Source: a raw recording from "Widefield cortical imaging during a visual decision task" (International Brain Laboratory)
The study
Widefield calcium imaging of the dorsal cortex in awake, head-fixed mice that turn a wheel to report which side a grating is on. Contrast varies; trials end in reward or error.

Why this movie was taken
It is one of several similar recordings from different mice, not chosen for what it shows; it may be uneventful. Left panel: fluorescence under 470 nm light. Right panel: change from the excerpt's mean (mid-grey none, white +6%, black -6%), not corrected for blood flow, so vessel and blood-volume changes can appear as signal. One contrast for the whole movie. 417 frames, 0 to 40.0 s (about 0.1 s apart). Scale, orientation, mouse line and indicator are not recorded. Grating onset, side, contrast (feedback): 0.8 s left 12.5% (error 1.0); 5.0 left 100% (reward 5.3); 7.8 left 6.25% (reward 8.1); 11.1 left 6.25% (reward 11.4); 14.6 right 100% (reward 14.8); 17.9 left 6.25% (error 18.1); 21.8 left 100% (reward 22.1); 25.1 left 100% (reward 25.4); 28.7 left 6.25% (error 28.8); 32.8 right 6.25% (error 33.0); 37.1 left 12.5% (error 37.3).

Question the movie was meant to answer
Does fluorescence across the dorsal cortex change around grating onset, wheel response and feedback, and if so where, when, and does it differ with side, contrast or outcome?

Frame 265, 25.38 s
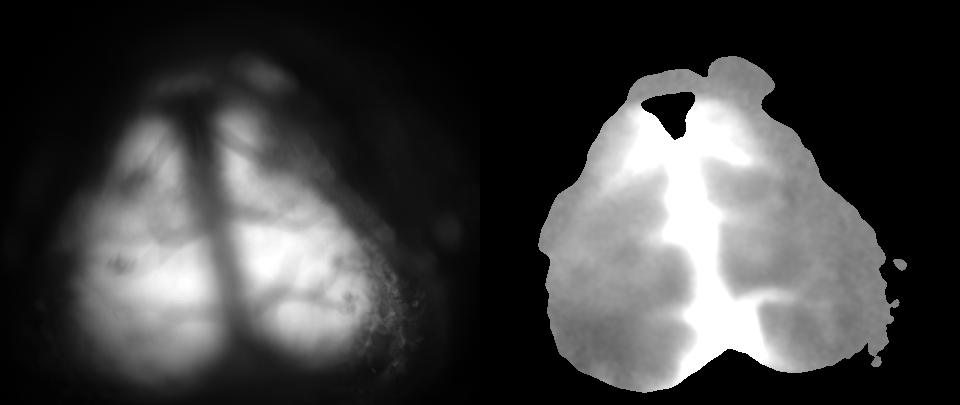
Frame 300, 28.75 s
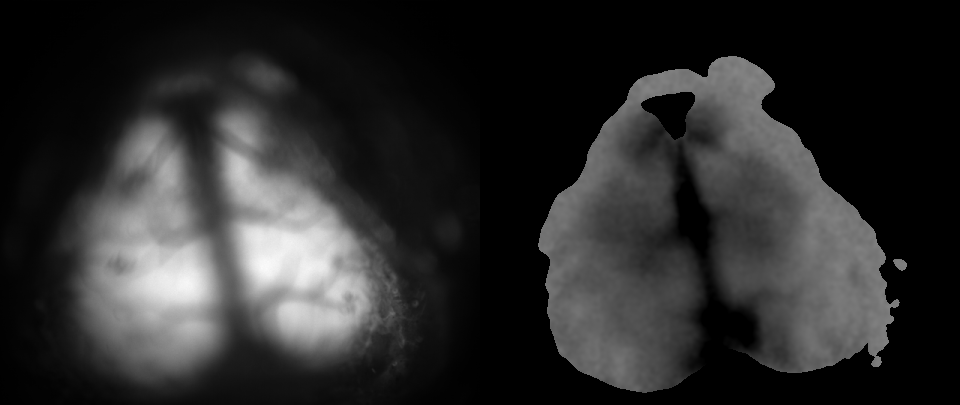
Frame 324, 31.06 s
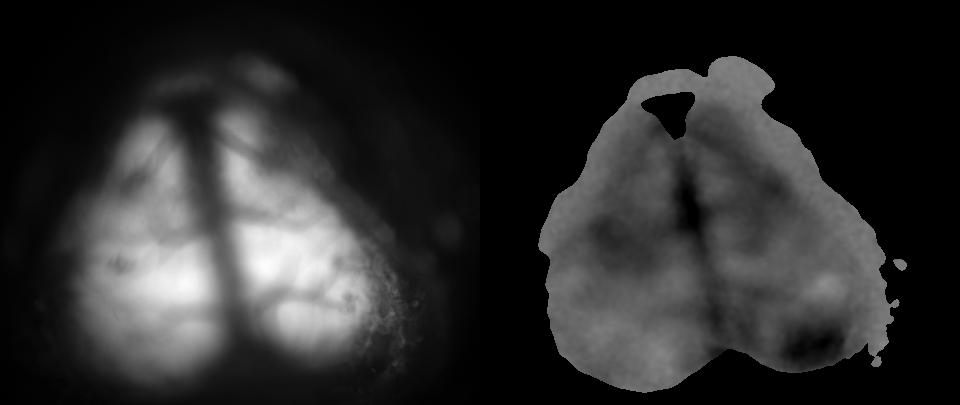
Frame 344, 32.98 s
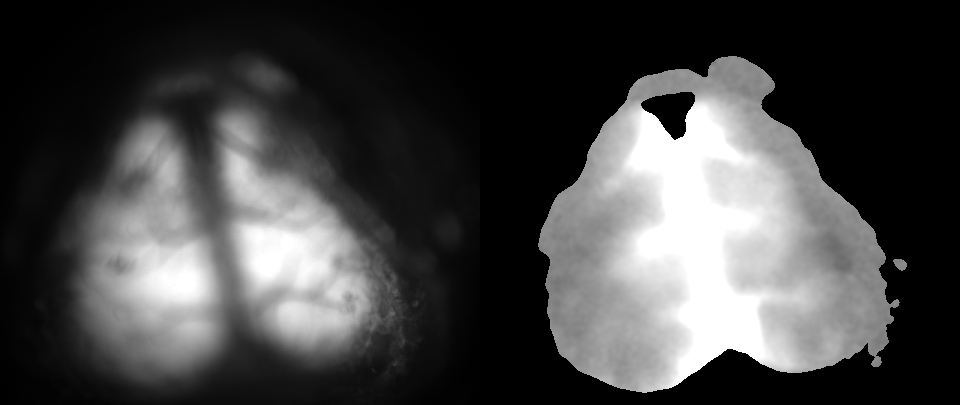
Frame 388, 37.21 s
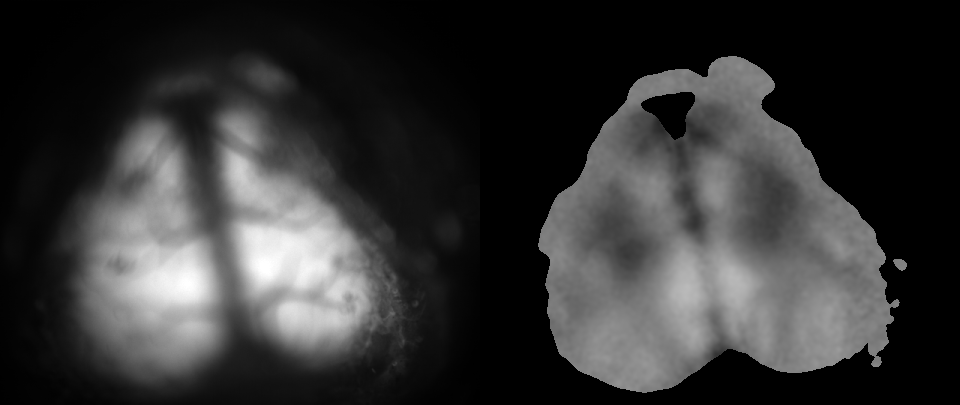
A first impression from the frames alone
One-sided, compact deep dimming of posterior cortex after the global event, with its own time course. Seen: as the global event subsides this region is still bright, then by 30.8 to 31.1 s it is a compact dark patch with no mirror counterpart. It recovers to near average by about 31.9 s while limb cortex and sinus continue darkening. Inference: the dimming is local, through silencing of overactive neurons or delayed blood inflow. Its restriction to one side after a bilateral event is unexplained. A focal discharge, local vascular reactivity or uneven window contact could each break the symmetry.

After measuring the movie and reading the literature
One visual-cortex spot dims after a big brightening
About a second after a large brightening of both halves of a mouse's cortex, one compact spot at the back of one side went dark for about a second, much more than the other side; this was seen once, and whether nerve-cell quiet, blood flow or coincidence caused it cannot be told from this recording.

What cannot be tested comes first: there is no 405 nm channel, electrical record or eye video, so the cause of this dimming is open. The dimming itself is real, and it was seen once.

At 29.4-30.4 s nearly the whole cortex of this mouse brightens, the largest rise in the excerpt. As it fades, a compact area of posterior-lateral cortex on the image-right side, probably visual, falls from +9.3% to -5.0% within 1.2 s, while its surround reaches -2.4% and the left posterior cortex -1.1%. No other moment in the movie separates patch from surround or from the left as much. Shift, saturation, display scaling and the choice of excerpt baseline do not produce it. A local focus change is not excluded.

Some of the description needs softening. The left side dips weakly at the same time. The sinus does not go on darkening. The level is only a little below what this cortex reaches when the whole cortex is dim (-4.3% at frame 263); the unusual thing is that one spot goes there while its neighbours stay up.

I first read this as an undershoot that grows with preceding activation, and FD_14 as a repeat. Counting every posterior peak in the four movies does not support that. The side with the higher peak had the deeper later low in 12 of 24 cases, and in 10 of 22 without the two events that suggested the idea. FD_14 does dim locally 1.1-1.3 s after a 12.6% brightening, but equally deep dips follow ordinary activity, and its most local dark spot comes before the brightening. Compact right posterior dimming therefore occurs in a second mouse without needing a surge. That makes coincidence a serious rival.

For this single event I still think a local after-effect of the surge slightly more likely than coincidence, from timing alone. Whether neurons went quiet or blood flowed in is undecided: the steep fall leans weakly to the first, the delay suits the second, and the vessel-texture test did not separate them. Grating removal is unlikely: the fall starts before the nominal timeout end, and four of four other error trials show nothing.

The nearest published result opened is post-activation depression in mouse visual cortex after stimulation, which shrinks but persists after blood correction (PMC11002944). What is left here is one spontaneous, unequal case. The record has no paper to compare with. The decisive test is the 405 nm trace of patch and partner after every large event in the sessions.

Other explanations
1. Local dimming unrelated to the surge, falling there by coincidence (about 35%). For: FD_14 shows compact right posterior dips without a large surge (frame 114, -5.1% after a 3.8% peak, core-ring -3.5; frame 73, core-ring -5.1, before its flash). Against: in the main movie the event dip is the deepest of its kind and follows the largest brightening.
2. Delayed blood inflow (about 35% as mechanism, overlaps with after-effect). For: uncorrected 470 nm signal, delay about 1.2 s; in FD_28 dark vessels are visible during dimming after its large event. Against, weakly: abrupt, compact, no extra vessel imprint. The texture test cannot decide: slope -0.58 in the dip against -0.40 at the peak and -0.28 to -0.75 in other dim frames, and reversed in FD_14.
3. Neuronal silence (about 45% as mechanism). For: steep fall, level near the area's ordinary floor. Against: no direct record.
4. Grating removal or visual response (about 5%, within rival 1). The 2 s error timeout ends near 30.8 s. Against: patch-minus-ring already falls at 30.58-30.67 s; contrast was 6.25%; 4 of 4 other error trials show no dip at feedback +2 s (+0.26, +0.34, +1.15, -0.18 against -2.6), though they differ in side or contrast. Eye movement or lid closure is untested.
5. Focal discharge (about 5%). No local onset in the patch was seen; the surge lasted about 1 s and occurred once.
6. Optical (about 5%). Lateral shift, saturation and display scaling are excluded; local focus change under the speckled lateral edge is not. Gradient fit explains 15-29% of the dip.

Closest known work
Nearest: PMC11002944 (opened passages). Same: mouse visual cortex, widefield GCaMP6s, local activation followed by depression below baseline; the depression is reduced (p=0.12) but remains after haemodynamic correction, with oxyhaemoglobin raised. Differs: 10 s electrical or visual stimulation, slower, not spontaneous, no left-right comparison in the passages read. Left as new here: a single spontaneous, strongly unequal case, without blood correction.
PMC5604087 (opened passages): large, nearly always symmetric epileptiform flashes in GCaMP6 lines. Differs: brief, repeating; no later one-sided dimming in the passages read.
PMC5550430 (opened passages): V1 seizures and interictal events; no fluorescence decrease around the focus. Differs: drug-induced.
PMC8343016 (opened passages): calcium and blood volume in awake-mouse seizures. Differs: induced seizures.
PMC6510533 (opened passages): ongoing activity is less bilateral in monocular V1, so left-right mismatch there is ordinary. Differs: no surge or undershoot. Which part of V1 our patch is in is not known.
PMC12119086 (opened passages): GFP fluorescence in V1 falls during gratings through blood. Differs: two-photon averages.

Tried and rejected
Rejected as a rule: larger peak gives deeper undershoot on that side (12 of 24). Withdrawn: FD_14 as a repeat; its post-flash dip (-5.5%, core-ring -1.7 at frame 88, -3.2 at frame 91) is matched by dips at frames 114 and 127 after peaks of 3.8 and 2.2%. FD_28 right posterior cortex reached -5.3 to -6.1% with no large preceding peak, and broadly rather than locally (core-ring -0.7 to +0.1). Counter-example to the rule: in FD_36 a nearly one-sided peak (R 4.9, L 0.5%) was followed by -1.2 and -2.4%.
Stimulus offset: 4 of 4 other error trials without a dip. Displacement, saturation and display scaling, excerpt baseline. Vessel texture: inconclusive. Automatic compact-dark-spot search: it failed to rank the known patch, so its misses elsewhere are not evidence of absence.

